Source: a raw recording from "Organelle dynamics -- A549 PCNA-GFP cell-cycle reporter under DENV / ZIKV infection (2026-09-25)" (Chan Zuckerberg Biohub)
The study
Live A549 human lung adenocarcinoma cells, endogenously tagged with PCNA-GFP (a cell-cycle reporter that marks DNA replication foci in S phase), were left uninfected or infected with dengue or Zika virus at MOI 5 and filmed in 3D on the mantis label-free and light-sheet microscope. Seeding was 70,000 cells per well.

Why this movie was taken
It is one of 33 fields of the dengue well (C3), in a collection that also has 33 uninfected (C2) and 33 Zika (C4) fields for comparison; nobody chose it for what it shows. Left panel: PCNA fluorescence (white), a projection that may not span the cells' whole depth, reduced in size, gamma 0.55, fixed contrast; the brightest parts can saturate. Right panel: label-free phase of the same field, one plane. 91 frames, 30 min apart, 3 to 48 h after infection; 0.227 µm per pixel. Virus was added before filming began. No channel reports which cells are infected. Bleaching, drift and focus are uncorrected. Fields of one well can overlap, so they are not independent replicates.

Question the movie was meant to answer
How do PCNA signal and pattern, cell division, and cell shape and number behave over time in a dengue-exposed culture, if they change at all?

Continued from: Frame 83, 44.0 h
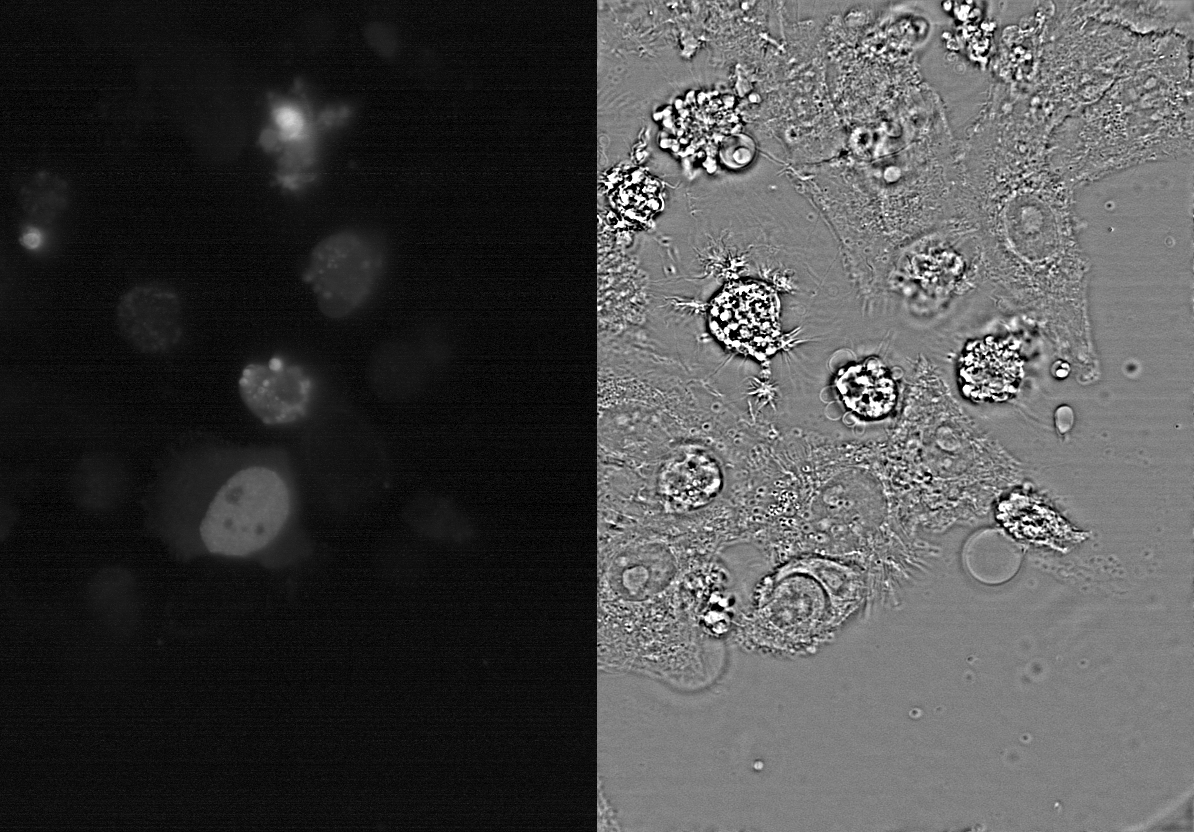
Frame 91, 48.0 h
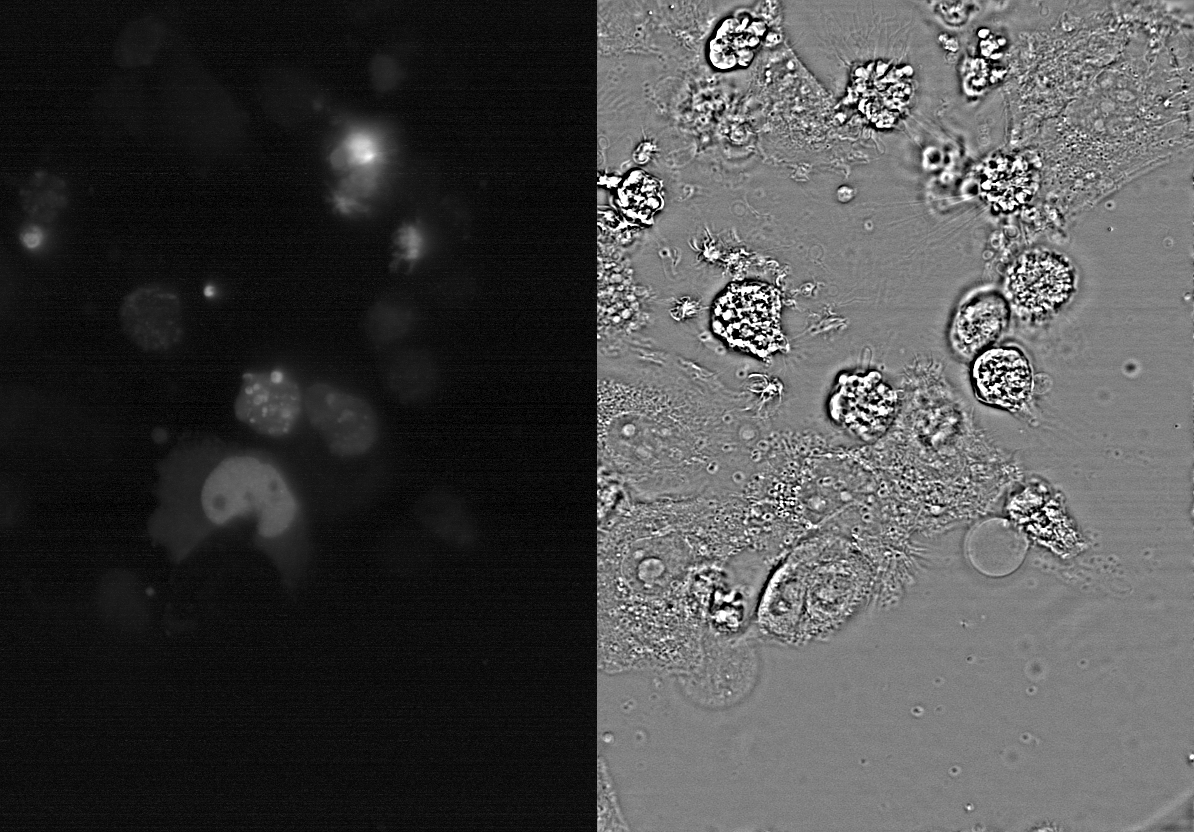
The sheet is coming apart as its bridging cells die. The large upper PCNA-poor cell blebs heavily at 46.5 h, and the neighbouring edge cell, still spread with a clear nucleus at 46.0 h, contracts from 46.5 h. By 47.5 h compact bodies replace both, and bare substrate opens. No daughters appear, so apoptosis is likely. Older PCNA-labelled corpses shift as this happens, probably carried by contracting or detaching cells, and small bright fragments appear.

The lower labelled daughter is still alive, but its nucleus indents from 45.5 h and becomes a crescent by 48.0 h. A matching notch in its cytoplasm faces the oval pair of PCNA-poor cells beside it, suggesting that they press into it. PCNA stays nuclear and free of strong foci, so the envelope holds, and no mitosis follows more than 32 h after S-phase entry; an arrest in S or G2 fits. Its sister's nucleus also deformed before dying, so early stress is possible.

Overall, death has overtaken the division that continued until at least 43 h. Uninfected fields of the same experiment have by now closed into living sheets with few or no compact bodies, which supports dengue cytotoxicity, although no marker shows that these particular cells were infected.

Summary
PCNA-GFP reports the replication clamp: foci mark active forks, diffuse nuclear signal fits G1 or G2, and signal throughout the cell marks envelope breakdown. One labelled cell completed this cycle. It showed S-phase foci at 3.0 h, lost nearly all by 5.5 h, entered mitosis at 7.5 h and had two spreading daughters at 8.0 h. They rejoined a migrating sheet. The lower daughter entered S phase at 15.5 h, but its strong foci faded by 20.5 h to a weak, fine texture that persisted to at least 44 h, without mid- or late-S patterns or mitosis. The upper daughter never showed foci and died by 36 h.

PCNA-poor neighbours divided throughout, with daughters at 5.0, 7.5, 18.5, 27.0 and 42.5 h. Death began with the lobed, reporter-bright cell at 15.5 h, reached PCNA-poor cells from 22.0 h and accelerated after 33 h. Blebbing and shrinkage without daughters suggest apoptosis. By 48 h much of the sheet had become compact bodies and bare substrate, although some spread cells survived.

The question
The movie answers this for one field, and comparison fields help with cause. PCNA went through a normal-looking S-to-mitosis sequence early (3.0 to 8.0 h); later, one daughter's replication pattern faded and stalled, and the other showed no S phase. Division did not stop: it was still seen at 42.5 h and probably at 43.0 h. Cells stayed flat and migratory until about 15 h, then increasingly blebbed, rounded and detached.

In three uninfected fields, open substrate closed from 26-56% of the field to none by 48 h, with few or no compact bodies. In three dengue fields, 9-36% stayed open and many compact bodies accumulated. This supports a dengue effect on survival, though each condition is one well, starting density varied and infection is unmarked. The Zika field was not compared.

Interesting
1. The lower daughter's S phase looks abnormal. Uninfected nuclei kept strong foci for about 12.5 to 14.5 h, their foci coarsened, then vanished within 30 min to smooth PCNA. Here foci faded after 5 h into a lasting weak texture. A sister pair in another dengue field did much the same. Low-dose hydroxyurea also leaves HeLa cells with small, diffuse foci and a prolonged S phase [PMC3447815], so fork stress is plausible. Confidence is high for the altered pattern, low for its cause. EdU pulses, γH2AX and viral antigen staining would test it.

2. The upper daughter's nucleus folded before death, and the lower's became a crescent facing an oval pair of cells by 48 h. Stress, compression or early cell-in-cell invasion could explain this. The deformation is clear; its cause is not. Full 3D stacks with membrane and lamin labels, plus ROCK inhibition, could separate these.

3. The lobed cell's corpse kept condensed PCNA for 18 h, then ruptured: a PCNA-filled balloon about 15 µm across appeared at 33.5 h and was gone by 34.0 h, with about half the corpse's signal. Leakage into a blister or engulfing vacuole is plausible (moderate confidence). Annexin V, a membrane-impermeant DNA dye and lysosomal markers would distinguish them.

